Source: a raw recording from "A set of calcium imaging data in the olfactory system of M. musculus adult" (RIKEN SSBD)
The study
Two-photon GCaMP calcium imaging in living adult mice, at several levels of the olfactory system, compares activity during nasal airflow (natural breathing, artificial sniffing or continuous flow) and during odors at several dilutions.

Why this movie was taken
It is one recording of many, an odor trial labelled 'bz2000', read as benzaldehyde 1:2000. It films olfactory bulb glomeruli; that the signal is from mitral/tufted cell dendrites is inferred, and the GCaMP variant is not recorded. Artificial sniffing, about one cycle per 0.6 s, is inferred. Both panels show the same 493 x 24 µm strip (0.66 µm per pixel, enlarged 3x). Top, gray: fluorescence, lightly smoothed. Bottom: dF/F against the mean of 36-41 s, 4 µm blur: black no change, red +30%, yellow +80%, white +150% or more, blue -25%, cyan -50%. The 265 frames, 0.105 s apart (each the mean of 3 scans), cover 36.0-63.8 s of a 70 s recording. Stimulus times are not recorded; onset near 43 s is inferred from other sampled trials, and offset is unknown. There is no breathing trace and no motion or bleaching correction, so tissue shifts or focus changes can also alter the colours.

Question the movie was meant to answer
Does fluorescence along this strip change around the presumed odor period, and if so where, when and in which direction?

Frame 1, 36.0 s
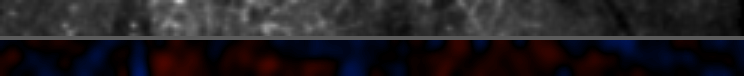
Olfactory bulb glomeruli are resting here before the presumed odor. In each glomerulus, axons of olfactory sensory neurons expressing one receptor type release glutamate onto the apical dendritic tufts of mitral and tufted cells, while periglomerular and other local interneurons limit that input and can suppress neighbouring glomeruli. GCaMP, probably in the mitral/tufted dendrites, brightens when calcium enters during synaptic excitation and spiking, and dims if ongoing activity is suppressed. Because a mouse glomerulus is usually 50-100 µm or so across, this 493 µm strip should cut through several, each with its own receptor tuning. The brighter, mottled stretches are probably dendritic neuropil with small bright processes, and the dark gaps probably borders or blood vessels, including one thin oblique line.

Airflow alone can drive sensory neurons, some of which respond to mechanical pressure, so inhalation may already be pacing these tufts. Benzaldehyde will test which glomeruli add excitation or suppression to that background.

At 36.0 s dF/F is only a weak patchwork, with slight increases mostly over the brighter neuropil and slight decreases between, all well short of strong activation. This may be one phase of sniff-locked activity, but noise or small tissue shifts could equally produce it; a single frame cannot separate them.

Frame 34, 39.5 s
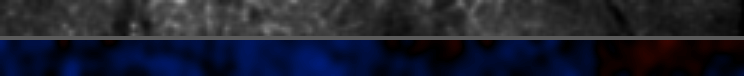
The glomeruli are in their resting state, and each artificial sniff already drives a small calcium pulse through the tufts. Calcium in the brightest neuropil and in the neuropil leading to the oblique dark line rises and falls about every 0.6 s, mostly within 5-10% of baseline, with crests up to about +12% in the second of these near 37.9 and 39.1 s and troughs near 37.6 and 39.5 s. The frame at 39.5 s catches one of those troughs. Because this period supplies the baseline, such dips need not mean inhibition.

The rhythm is selective. The two central regions pulse nearly together, the flank beyond the dark gap only faintly, and the tissue beyond the oblique line not measurably. Dendrites in one glomerulus share sensory input and are electrically coupled, so they rise and fall as a unit. Sensory neurons are sensitive to air pressure, and in rats some mitral/tufted cells adopt a respiratory rhythm under odor-free airflow [PMC3027679], so these are probably airflow responses of particular glomeruli. The bright processes hold their places, which makes a sideways shift an unlikely source; breathing-linked focus changes are harder to exclude but should not spare the tissue beyond the line.

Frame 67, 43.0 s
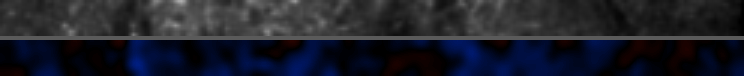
The glomeruli still show no odor response at 43.0 s; the tufts are in the trough between two sniff-driven pulses, a few percent below baseline. If odor is only arriving now, this is expected: benzaldehyde must reach the epithelium, sensory neurons must transduce it through their cAMP cascade, and GCaMP must then brighten.

Since 39.5 s both central regions have kept pulsing with each sniff. The neuropil leading up to the oblique dark line swings from about -6% at 40.0 s to +6% at 40.8 s, +12% at 41.5 s, -7% at 42.4 s and +6% at 42.7 s, so it is not held below baseline and there is no sign of sustained inhibition. Tissue beyond the line stays flat, so its glomerulus probably receives little airflow drive.

A small patch at the far edge of the brightest neuropil pulses more strongly than its surroundings, reaching about +22%, briefly over +30% in spots, at 41.5 s and +17% at 42.1 s, and returning near or below baseline between crests. These dendrites probably belong to a glomerulus, or part of one, with stronger airflow input or more excitable cells. Local pulses of this kind precede any odor-sized change.

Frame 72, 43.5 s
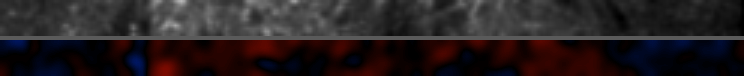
The glomerular tufts in the middle of the strip pass through another sniff-driven calcium pulse. They are about 4% below baseline at 43.0 s, rise to roughly +10 to +12% at 43.3-43.4 s and are falling by 43.5 s. The brightest neuropil brightens first, by about 0.1 s, with the neuropil leading to the oblique line catching up at the crest and a weaker zone between them that may be a border between glomeruli.

The rise stops at that line and at the dark gap on the opposite side, with tissue beyond both at baseline. This selectivity suggests that one inhalation drove a burst from particular sensory-neuron populations, boosted by dendrites sharing excitation within each glomerulus.

Its size and timing match the earlier pulses, which recur every 0.6 s and reached about the same height at 41.5 s. It is therefore probably an ordinary airflow response rather than a first odor-bearing sniff; odor input should appear as a larger or longer rise on a later cycle.

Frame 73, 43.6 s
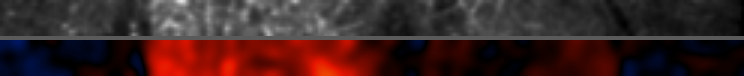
The tufts in the brightest neuropil now take up calcium abruptly and together, the start of the stimulus response. Within one 0.1 s step they go from about +4% to about +20%, with spots above +30%, and they do so ahead of the next sniff crest. That is already about twice the height of any pre-stimulus pulse averaged over this territory.

The response is selective: it stops sharply at the dark gap on one side and fades into the weak zone on the other. The neuropil leading to the oblique line stays only a few percent above baseline, and tissue outside both remains near or below it. At roughly 150 µm, the active stretch may include more than one glomerulus.

Such synchrony probably reflects a sensory-neuron volley amplified by dendritic coupling. Whether the driver is benzaldehyde cannot be read from the onset alone: in a companion recording of the same field, increased nasal airflow makes this region and its neighbour rise at almost the same moment. There the two start together, so the head start seen here may reflect earlier or stronger odor input to these glomeruli. The regional limits make a focus shift less likely, but one frame cannot show whether the rise will last.

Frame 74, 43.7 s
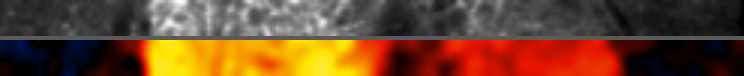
The tufts in the brightest neuropil keep filling with calcium, more than tripling their rise in 0.1 s, from about +20% to about +60 to +80%. The neuropil leading to the oblique line has now joined them, going from a few percent above baseline to roughly +30%. Its lag, about 0.1 s at the foot of the rise, is therefore a difference in timing and strength, not a response confined to one region.

The later region ends sharply at the oblique line, and the zone between the two stays only weakly raised, so these are probably separate glomeruli with their own sensory input. Stronger or higher-affinity input would drive its tufts to threshold sooner, and in other work the onset of glutamate input differs between glomeruli by tens of milliseconds to about 0.1 s [PMC8059884]. A smaller response with the same onset could also look late here. In the companion recording with increased airflow the two regions climb in step, so the lag probably comes from the odor rather than from fixed wiring, though one trial of each cannot settle it.

Tissue outside both regions stays near or below baseline, which argues against a general focus change. The rise far exceeds the 43.3 s sniff pulse, but a sudden increase in airflow alone rises nearly as fast, so speed and size at this moment do not single out benzaldehyde.

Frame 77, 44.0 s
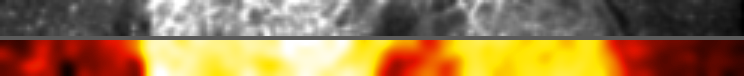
The two active glomerular regions approach a first peak as their calcium rise slows. Tufts in the brightest neuropil climb steeply through 43.8 s, then gain little, ending mostly above +100%, with a patch toward the weak zone near +150%. The neuropil leading to the oblique line keeps trailing, reaching about +80% at 43.9 s and then nearly levelling. This slowing probably means the sensory volley is waning as local inhibition builds and calcium is cleared, although GCaMP kinetics also smooth the curve.

Activity is no longer confined to these regions: tissue beyond the dark gap and the oblique line rises from near or below baseline to roughly +10 to +30%. Next to the gap the increase grades away from the active tufts, as stray light from them would, but a separate patch farther out suggests some weak local excitation. Neither flank shows surround suppression now. The large contrast at the borders still argues against a simple focus shift.

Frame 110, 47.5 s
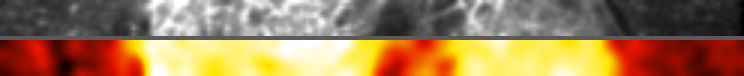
The two responding glomerular regions are now in a sustained, high-calcium state on which every sniff is stamped. The first crest at 44.0 s was not the maximum: calcium in the brightest neuropil reaches successive crests near +140% or more at 44.4-45.7 s, with parts beyond +150%, and its average over a sniff then eases from about +135% to +105-110% by 47.5 s. The neuropil leading to the oblique line averages about +105% near 45 s and stays near +95 to +100%. Both swing by roughly 25 to 40 points every 0.6 s, so each inhalation renews the sensory drive before GCaMP has decayed.

Persistence now favors benzaldehyde over airflow alone. In the companion increased-airflow recording of this field, the same regions peak at about +77% and +90% and have fallen to averages near +25 to +35% by this time. Here they are larger and hold far better, although an airflow component may be included. The selective easing suggests receptor adaptation or presynaptic inhibition in the more strongly driven glomeruli; uniform bleaching should have lowered both. In other work, successive odor inhalations produce adapting glutamate input in some glomeruli and steady or growing input in others [PMC8059884].

Beyond the oblique line, tissue rises to about +20 to +25% by 44.6 s and then stays there, weakly swinging with the sniffs. The airflow trial raises it by only about 5%, so weak odor excitation is possible, but stray light from its brighter neighbour could contribute.

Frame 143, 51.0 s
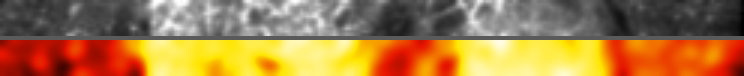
A third territory, beyond the oblique line, is now recruited late and slowly while the first two stay active. Its calcium, averaged over a sniff, climbs from about +21% at 47.5 s to +30% at 49 s, +44% at 50 s and nearly +60% around 51 s; the frame at 51.0 s shows less because it catches a low phase of the sniff. The flank beyond the dark gap stays low, and the neuropil leading to the line holds near +100%, so neither stray light nor a global brightness change explains this rise. A less active strip beside the line also separates the two territories.

These are probably tufts of another glomerulus with weaker benzaldehyde input, building up over several sniffs, or being released from inhibition; in other work glutamate input to some glomeruli grows over repeated odor inhalations [PMC8059884]. Increased airflow leaves this territory nearly silent in the companion recording, so its recruitment appears specific to the odor trial. Its sniff swings are opposite to those of the first two territories. The tissue has slid by roughly 1 µm since the stimulus began, so a local focus change could still contribute.

The brightest neuropil keeps easing, to about +90% per sniff, while its neighbour does not decline. That strengthens the case for glomerulus-specific adaptation or presynaptic inhibition, and fits poorly with odor withdrawal.

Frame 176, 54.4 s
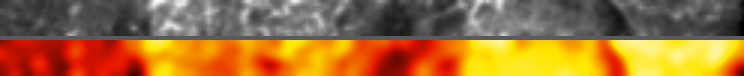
The responding glomeruli are changing rank: the late-recruited territory beyond the oblique line strengthens as the first responders weaken. Its tufts step up quickly at 51.2-51.4 s, average about +75% by 52 s and reach about +95% by 54 s, with fine processes brightening in place. The strip beside the line stays low, so this remains a separate territory. Because it was dim at baseline, the absolute gain is smaller than dF/F suggests. The slow sideways slide of the tissue has levelled off, yet the rise continues, which makes displacement a poor explanation for it.

Averaged over each sniff, the brightest neuropil falls from about +90% to +74%, and the neuropil leading to the line, until now steady, eases from about +99% to +90%. The frame at 54.4 s shows lower values because it catches a trough in both. Their sniff swings stay large, so inhalations still deliver drive and benzaldehyde has probably not stopped. Opposite trends rule out uniform bleaching.

The late tufts are high when the first responders are in their troughs and dip when they crest. Waning lateral inhibition from the early responders could release the late tufts and give this opposition, but slowly accumulating input with a different sniff phase would look similar.

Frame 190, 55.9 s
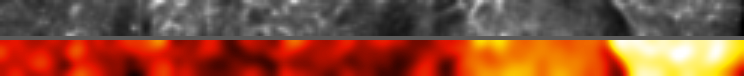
The first-responding glomeruli now lose their excitation quickly, probably because the stimulus has stopped arriving. Until 55.4 s their tufts rise and fall with each sniff: the brightest neuropil swings between about +55% and +84%, cresting at 54.6 s and again at 55.3 s. It then drops to roughly +10 to +35% by 55.9 s, when another crest is due. In the companion increased-airflow recording the same regions lose their remaining response between about 55.5 and 56.9 s, which fits a common stimulus end some 12 s after onset. The flank beyond the dark gap does rise again at 55.9 s, hinting that sniffing continues. The neuropil leading to the oblique line falls less, to about +55%, so its input or calcium probably decays more slowly.

Tufts beyond the line swing oppositely, dipping to about +80 to +85% at 54.6 and 55.3 s, reaching about +114% at 55.0 s between them, and climbing to about +120% just as the first responders collapse. That step fits release from lateral inhibition, because it comes when the strongest neighbours fall silent. Different sniff-phase tuning, an odor-offset response or breathing-linked focus shifts could also explain parts of it; off responses are known but uncommon in bulbar glomeruli [PMC3578271].

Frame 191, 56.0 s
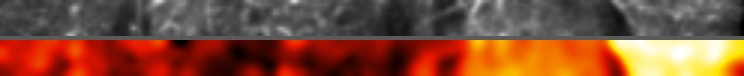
The most strongly driven early tufts go on losing calcium, while the other responding glomeruli hold theirs. The brightest neuropil falls from roughly +10 to +35% to mostly +5 to +25%, with small patches at baseline, so little is left of the +80 to +100% it carried 0.6 s earlier. So steep a fall probably means its sensory drive has nearly ceased, perhaps helped by inhibition, but no clear drop below baseline shows active suppression.

The neuropil leading to the oblique line stays near +55 to +60% and the late territory at about +120 to +150%. If GCaMP decay alone set the pace, these would be fading alongside it, so they probably still receive excitation or clear calcium more slowly. Small processes keep their places, arguing against sideways movement, though a local focus change remains possible. One step cannot separate odor offset from a deep sniff trough; a rebound on the next cycle would weaken the offset reading at 55.9 s.

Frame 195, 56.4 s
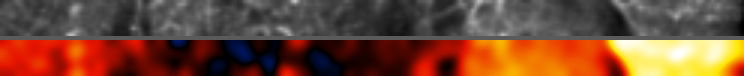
The most strongly driven early tufts finish losing their odor excitation, and small parts of them slip just below baseline. Most of the brightest neuropil now lies between baseline and about +15%, averaging only a few percent. Small dips appear at 56.1 s and deepen until 56.3 s, to about -10% in about a twentieth of the territory. No rebound has come by 56.4 s, close to when a second sniff crest would be due, which strengthens the case that the stimulus has ended.

The dips could reflect lingering inhibition, or loss of the airflow-driven activity included in the baseline. Increased airflow alone is followed in the companion recording by a dip of about 10% in these same tufts, so odor is not needed to produce one. Small processes among them stay near +30%, so uniform bleaching is unlikely, while the slight tissue shift at this time could produce such a patchwork.

The neuropil leading to the oblique line rises briefly at 56.1 s, then returns to about +50%, and the late territory slips only slightly, from about +125% to just under +120%. Both probably still receive drive. The flank beyond the dark gap gains weakly until 56.3 s, then slips back, possibly following airflow.

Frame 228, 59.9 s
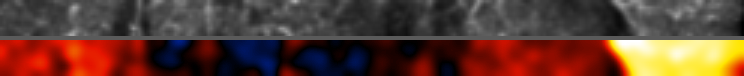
The second early-responding glomerular territory, in the neuropil leading to the oblique line, now loses its excitation well after the first. Its tufts hold near +50 to +55% through 58.1 s, ease to about +40% at 58.4-58.7 s, then fall to about +28% at 59.4 s and +18% at 59.9 s. A plateau followed by a drop does not look like passive GCaMP decay; these dendrites probably kept receiving drive, from lingering odor or recurrent excitation, until it failed. After increased airflow alone, this territory instead falls below baseline together with the first, by about 57 s. The prolonged tail is therefore a feature of the odor trial, and it need not mean that benzaldehyde was still being delivered after 55.5 s.

The brightest neuropil shows no large rebound; it averages near baseline, with dips of about -10 to -20% over a fifth to a third of its area. Mild suppression or lost airflow drive is possible, although small tissue shifts could also dim patches.

Beyond the line, the late territory stays at about +110 to +120%. Its independence from its neighbour suggests persistent local excitation. A lasting focus change is less likely than before, because the sideways shift of the tissue is already shrinking without its signal following. The flank beyond the dark gap has crept up to about +30 to +35%.

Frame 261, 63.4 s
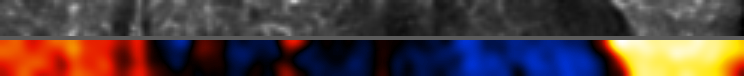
The tufts leading to the oblique line pass from excitation to below their pre-odor level. Their calcium slips from about +18% to baseline by 61.0 s, falls to roughly -9% by 61.6 s, then slows and settles near -14% by 63.4 s. GCaMP decay alone should stop near baseline, so these dendrites have probably lost part of the airflow-driven activity counted in that baseline, through receptor adaptation or lingering inhibition. The same territory settles near -17% after increased airflow alone in the companion recording, so an undershoot is a repeatable aftermath of strong drive there and does not require benzaldehyde. Glomerular responses to an odor can stay reduced for minutes after 30 s exposure, in work that points to reduced sensory input [PMC4585128]; a similar process could be acting here.

The late territory has eased only slightly, from about +115% to +105 to +110%, and was high long before this fall began, so any inhibition from it would have to build up slowly. The flank beyond the dark gap creeps from about +34% to +37%, continuing a slow climb since about 48 s; it does the opposite after airflow alone, returning to baseline. The brightest neuropil averages at or just above baseline, with patches below.

Uniform bleaching cannot produce these opposite trends. Much of the tissue's earlier displacement has now reversed while the signals persist, but a small focus change remains possible.

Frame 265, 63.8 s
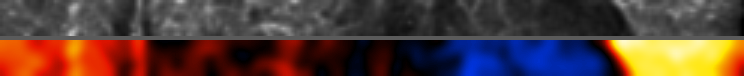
The tufts of the brightest neuropil rise from about baseline to about +9%, one more airflow-driven sniff pulse. They climb at 63.5 s, crest at 63.6-63.7 s and are easing by 63.8 s. Similar crests have recurred about every 0.6 s, at 62.5 and 63.1 s among others, and approach the height of the pre-odor pulses, so this territory has largely regained its airflow response and the dips noted at 59.9 and 63.4 s were partly sniff troughs.

The neuropil leading to the oblique line barely joins in, staying near -12 to -15%, although before the stimulus both territories pulsed equally and together. Its sniff swing is now about a fifth of its earlier size. Its tufts have probably become less responsive to airflow, through adaptation or lingering inhibition; a lasting focus change could look similar, but this territory also ends depressed, with weakened pulses, after increased airflow alone.

The flank beyond the dark gap holds near +38%, and the late territory remains at about +95 to +110%, dipping as the brightest neuropil crests. That opposition to the sniff rhythm of its neighbours has lasted since its recruitment. The movie ends before either returns to baseline, leaving the origin of their persistent signals unresolved.

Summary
Each glomerulus pools sensory axons expressing one receptor type onto mitral/tufted dendrites, under local inhibition. GCaMP, probably in those dendrites, reports their calcium. At rest (36.0-43.5 s) two central territories pulsed by 5-12% about every 0.6 s, with each sniff. The brightest neuropil then rose abruptly at 43.6 s, and its neighbour leading to the oblique line followed within about 0.1 s. The first peaked near +140% or more around 45 s and eased to about +74% per sniff by 54 s; the second held near +100% until about 51 s. Both kept strong sniff swings. Beyond the line, a third territory built up from about 48 s, in opposite sniff phase, to about +120% by 55.9 s, and was still near +100% at the end. The first collapsed at 55.4-56.4 s. The second dropped after 58.1 s and settled about 14% below baseline. The flank beyond the dark gap crept up to about +38%. Probable mechanisms are receptor-specific input, adaptation and inhibition, none measured directly.

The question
Yes for where, when and direction; only partly for the cause. Two central territories increase from 43.6-43.7 s, are highest near 44.4-45 s and decline separately (from 55.4 and 58.1 s). The third increases late (48-56 s) and stays high, as does the weaker flank. The clearest decrease is in the neuropil leading to the line, from about 61 s. A companion recording of the same field with increased airflow helps divide the causes. Airflow also excites both central territories from 43.7 s (to about +77 and +90%), but that response fades to averages near +20% by 50-51 s, leaves the third territory almost unchanged, and ends with both central territories about 10 and 17% below baseline. So onset in the central territories is not specific to odor, whereas their larger, sustained calcium, the late territory and the second territory's slow tail belong to the odor trial. One trial of each, without stimulus times, is limited proof. The tissue slid 1-2 µm during the stimulus and largely returned while the late signal persisted, so drift is an unlikely main cause, though some focus change is not excluded.

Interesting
1. Neighbouring territories lost excitation seconds apart (about 55.5 and 58.5 s), although after airflow alone they fell together. One stimulus offset with simple GCaMP decay fits poorly; lingering odor or recurrent excitation may sustain the second. I am fairly sure of the timing, unsure of the cause. Test: record odor concentration and image sensory-axon calcium alongside the dendrites.

2. The late territory strengthened as the first weakened, rose further as it collapsed, and swung in opposite sniff phase. This could be release from lateral inhibition, slow input or an offset response. Other work found glutamate input itself growing, adapting or being suppressed over successive sniffs, with little evidence for lateral suppression [PMC8059884]. Confidence in the signal is fair, in inhibition low. Test: image glutamate and calcium together there, with local GABA-receptor block and a calcium-insensitive reference.

3. The territory leading to the line ended below baseline with sniff pulses about a fifth of their earlier size. Because airflow alone leaves it similarly low, the cause may be strong drive itself rather than benzaldehyde. Confidence is moderate. Test: longer recordings with a sniff trace, comparing airflow responses before and after odor, airflow and blank trials.

